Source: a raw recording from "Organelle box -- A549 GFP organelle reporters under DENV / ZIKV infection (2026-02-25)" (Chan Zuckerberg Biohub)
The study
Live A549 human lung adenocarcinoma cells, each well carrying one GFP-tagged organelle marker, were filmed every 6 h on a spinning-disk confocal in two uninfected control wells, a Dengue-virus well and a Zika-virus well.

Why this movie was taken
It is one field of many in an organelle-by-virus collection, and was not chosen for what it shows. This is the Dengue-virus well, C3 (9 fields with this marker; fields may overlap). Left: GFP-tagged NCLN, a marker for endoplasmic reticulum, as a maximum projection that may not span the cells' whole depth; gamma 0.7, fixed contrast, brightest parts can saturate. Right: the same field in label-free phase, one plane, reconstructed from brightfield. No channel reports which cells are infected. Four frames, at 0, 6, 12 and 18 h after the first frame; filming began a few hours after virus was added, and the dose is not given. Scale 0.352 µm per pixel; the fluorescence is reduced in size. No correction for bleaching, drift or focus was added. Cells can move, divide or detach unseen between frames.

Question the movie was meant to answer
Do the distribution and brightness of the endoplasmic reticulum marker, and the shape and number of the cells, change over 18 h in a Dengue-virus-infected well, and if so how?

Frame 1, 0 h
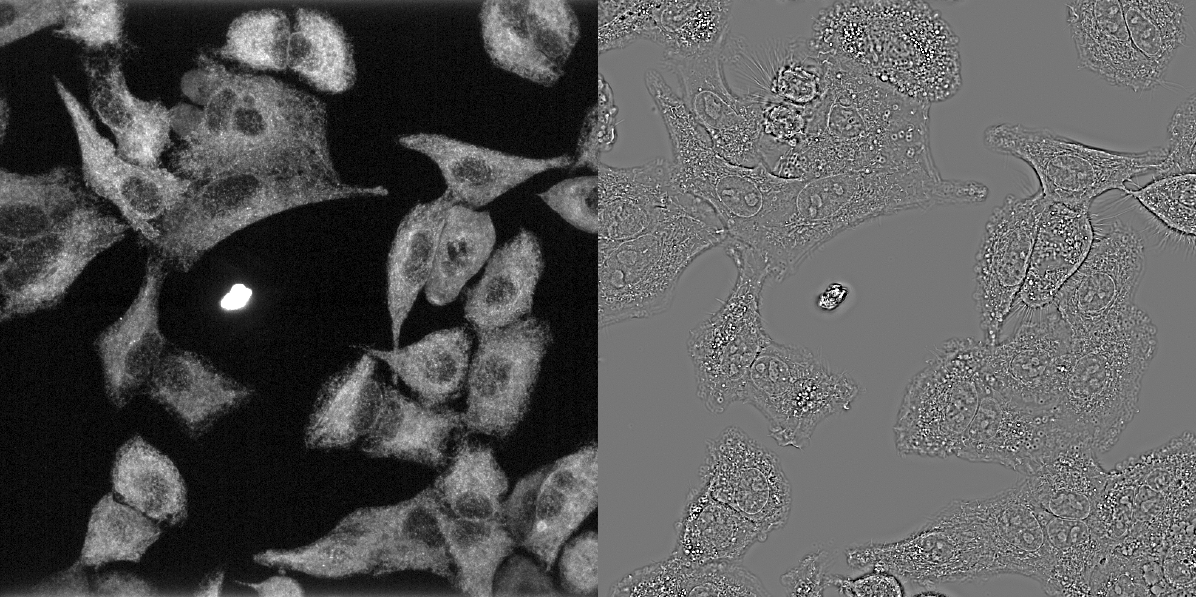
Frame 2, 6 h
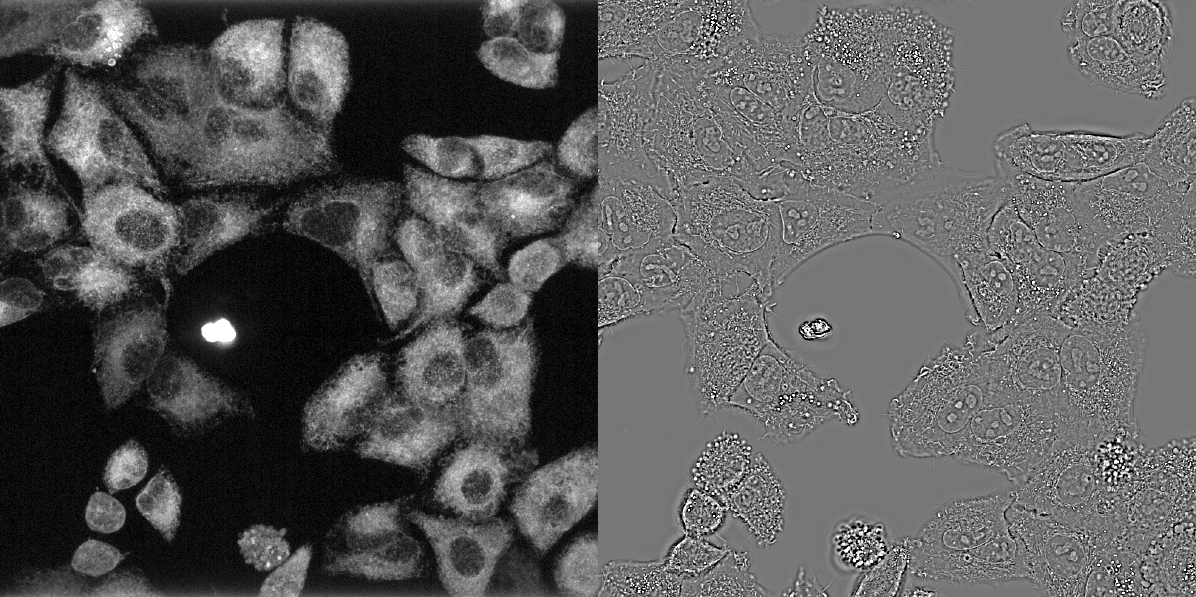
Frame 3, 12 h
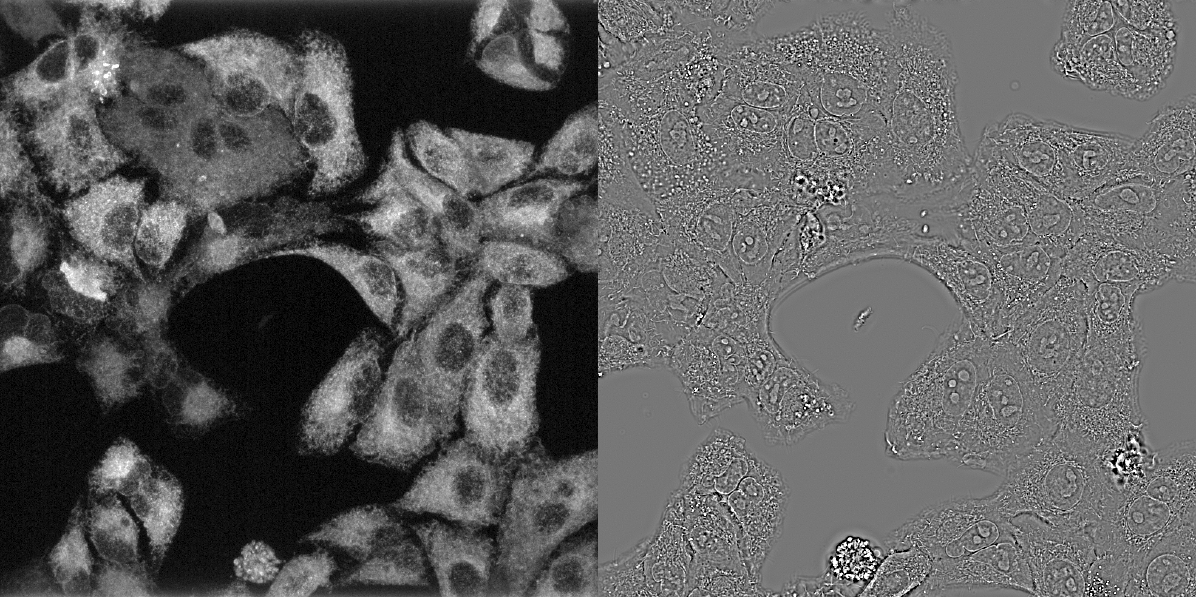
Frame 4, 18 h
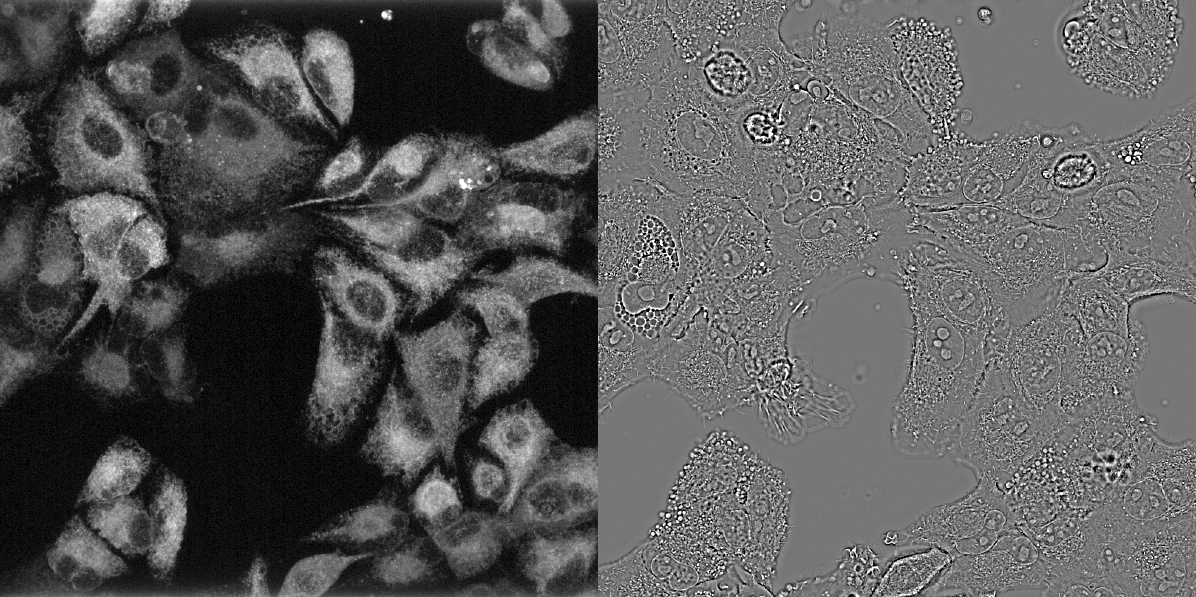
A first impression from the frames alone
A vacuole-filled cell whose ER marker outlines every vacuole while a dense NCLN mass sits against an indented nucleus. At 18 h one cell is packed with round, closely spaced vacuoles. NCLN draws a dim honeycomb around them, and a softer NCLN mass presses on the nucleus. Phase shows the same vacuoles, so they are real compartments and not gaps in the label. No vacuolated cell is obvious here at 12 h, so they became visible within one 6 h interval. Paraptosis-like vacuolation of ER origin is reported for Zika (PMC6971992). Finding it in a dengue well together with a compact ER mass suggests that one ER could split into a gathered compartment and a swollen compartment. ER sheets squeezed between endolysosomes or macropinosomes would also look like a honeycomb. My earlier notes record a similar cell in another dengue field and none obvious in three uninfected fields, but there is only one dengue well.

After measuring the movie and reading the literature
Dengue-well cells fill with ER-outlined bubbles
In two fields of one dengue well, one cell per field was filled at 18 h with watery bubbles outlined by an endoplasmic-reticulum protein, beside a clump of that protein near the nucleus; none was noticed in three uninfected fields, but infection of these cells and the source of the bubbles were not tested.

What could not be tested comes first: nothing in this archive reports infection, ER lumen or endosomes, and frames are 6 h apart. Cause, vacuole origin and order of events are therefore inferred.

What is seen: at 18 h one cell at the left edge of the field is crowded with round compartments about 2.8 µm across. Label-free phase shows dark, watery-looking interiors with bright rims, and the ER protein NCLN outlines the same structures. After correcting a 2-3 pixel panel offset, median NCLN ring/centre is 1.24 and 42 of 55 vacuoles have a rim; displaced rings give 1.07-1.11. A compact NCLN mass lies in the hollow of a kidney-shaped nucleus. Projection would sooner fill such lumens than invent rings matching a single phase plane, though it may exaggerate the mass.

It repeats once: a cell in DENV_1, same well, at 18 h (1.47, 44 of 51 vacuoles). That makes 2 cells in 2 dengue fields, against none noticed in 3 uninfected fields and 1 Zika field. At 12 h the presumed DENV_1 cell had a bright NCLN mass and no vacuoles, suggesting that ER gathers first. In the main field the predecessor is uncertain, so the order rests on one cell.

Several measurements do not help. A detector tuned on these cells separates the main cell from controls by only one count at one setting and not at another, and dead cells score as high. ER unevenness rises in both dengue fields and falls in three controls, but one control began as uneven as the main field ended, falling median brightness may contribute, and the Zika field is flat. Many cells with a bright mass have no vacuoles.

The best explanation is late dengue infection combining two known flavivirus effects: ER concentrated in perinuclear replication compartments, published for Zika and dengue (PMC10754076), and ER-derived vacuoles, published for Zika (PMC6971992). Dengue-associated vacuoles are also in print for blood monocytes (PMC8121593). What is left as new is the two states together in 2 cells of a dengue well: a new case of a known kind. I put swollen ER at about 55% and enlarged endosomes or macropinosomes with ER between them at about 35%; one DENV_1 vacuole seems to hold a particle, mildly favouring the latter.

The deciding test is 5-10 min imaging from 10 to 20 h with a luminal ER marker and dextran or LAMP1, then dsRNA/NS3 staining of the same cells, with blinded counts over all dengue, Zika and control fields.

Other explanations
1. Endolysosomal or macropinocytic vacuoles with ER squeezed between them. For: same honeycomb expected; A549 cells can undergo methuosis under a drug (PMC9267113, abstract only); one DENV_1 vacuole appears to hold a particle. Against: thin continuous NCLN walls, not decisive. About 35%.
2. Swollen mitochondria or mixed ER/mitochondrial paraptotic vacuoles: not tested; about 8%.
3. Lipid droplets: phase-dark interiors speak against; about 2%.
4. Background sick cell unrelated to virus (concerns cause and overlaps with 1-3): about 30%. Against: 0 in three control fields. For: only 2 cells, one well.
5. Projection or display artefact. NCLN is a maximum projection, downsampled and gamma-encoded; phase is one plane. Projecting would tend to fill lumens with out-of-plane ER rather than create rings that match single-plane phase rings, so it is unlikely to have made the vacuoles. It can weaken or misplace rims, and cell thickness or saturation can exaggerate the compact mass. Single-plane phase can miss vacuoles out of focus, so absence at 12 h or in controls is not proof.
6. Same cell counted twice in overlapping fields: surroundings differ, and image matching gave r 0.43, within the range for different-well pairs (0.36-0.68); the matching's positive control failed to run, so this rests on the surroundings.

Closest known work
NEAREST OPENED: PMC10754076 (passages): live super-resolution of ER; Zika, and similarly dengue, concentrates ER in perinuclear main replication compartments of 50-300 µm². Same: the compact ER mass. Differs: the passages returned for 'vacuol', 'swoll' and 'dilat' describe no vacuoles.

PMC6971992 (passages): review; Zika-infected cells form extensive ER-derived vacuoles by time-lapse and EM, ending in paraptosis-like death (Monel et al. 2017). Same: vacuoles. Differs: Zika. The primary paper, PMC5470047, was not in the open collection; whether it tested dengue is unknown to me.

PMC7508361 (passages): Zika-infected human myoblasts, strong vacuolization by EM. Differs: virus, cell type, fixed.

PMC9555206 (passages): Zika vacuoles in neural progenitors, more at 72 h.

PMC9640912 (passages): live dengue infection, perinuclear ER signal rises over 20 h; no vacuoles in the passages returned.

PMC8121593 (passages): dengue-exposed blood monocytes become vacuolated (82.5% versus 24.1% mock at 24 h), linked to TNF-alpha, without virion release. So vacuoles with dengue are already in print for another cell type.

PMC9267113 (abstract only): drug-induced methuosis in A549.

LEFT AS NEW: only the co-occurrence, in 2 cells of a dengue well, of an NCLN mass and NCLN-outlined vacuoles.

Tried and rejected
Automatic vacuole counting. First versions failed on the visible positives; their nulls were discarded. A check found the main cell (cluster 8; other frames at most 4) but scored DENV_1's cell only 3.

Registered detector. DENV_1's cell is top in its frame in settings A, B, C (15, 13, 14). The main cell is top in its frame in B and C (9), but not in A, where another spot scores 9. Controls reach 10 (A), 8 (B), 7 (C), so A does not separate the main cell from controls and B does so by one. A dead rounded cell in the main movie at 12 h scores 11 and a spot by a dying cell in ZIKV_3 at 18 h scores 10-13. All settings were tuned after seeing the positives. It therefore does not prove specificity; absence in controls rests on unblinded inspection.

Detections in setting B rise from 0 to 18 h in dengue (44 to 141; 39 to 122) but also in Zika (62 to 114), where no vacuolated cell was seen; controls 71 to 71, 41 to 42, 89 to 49. This counts granules and debris as well and is not used as evidence.

NCLN loss from vacuolated cells: not found. Wall brightness could not separate swollen ER from ER in gaps. The last literature search was refused.

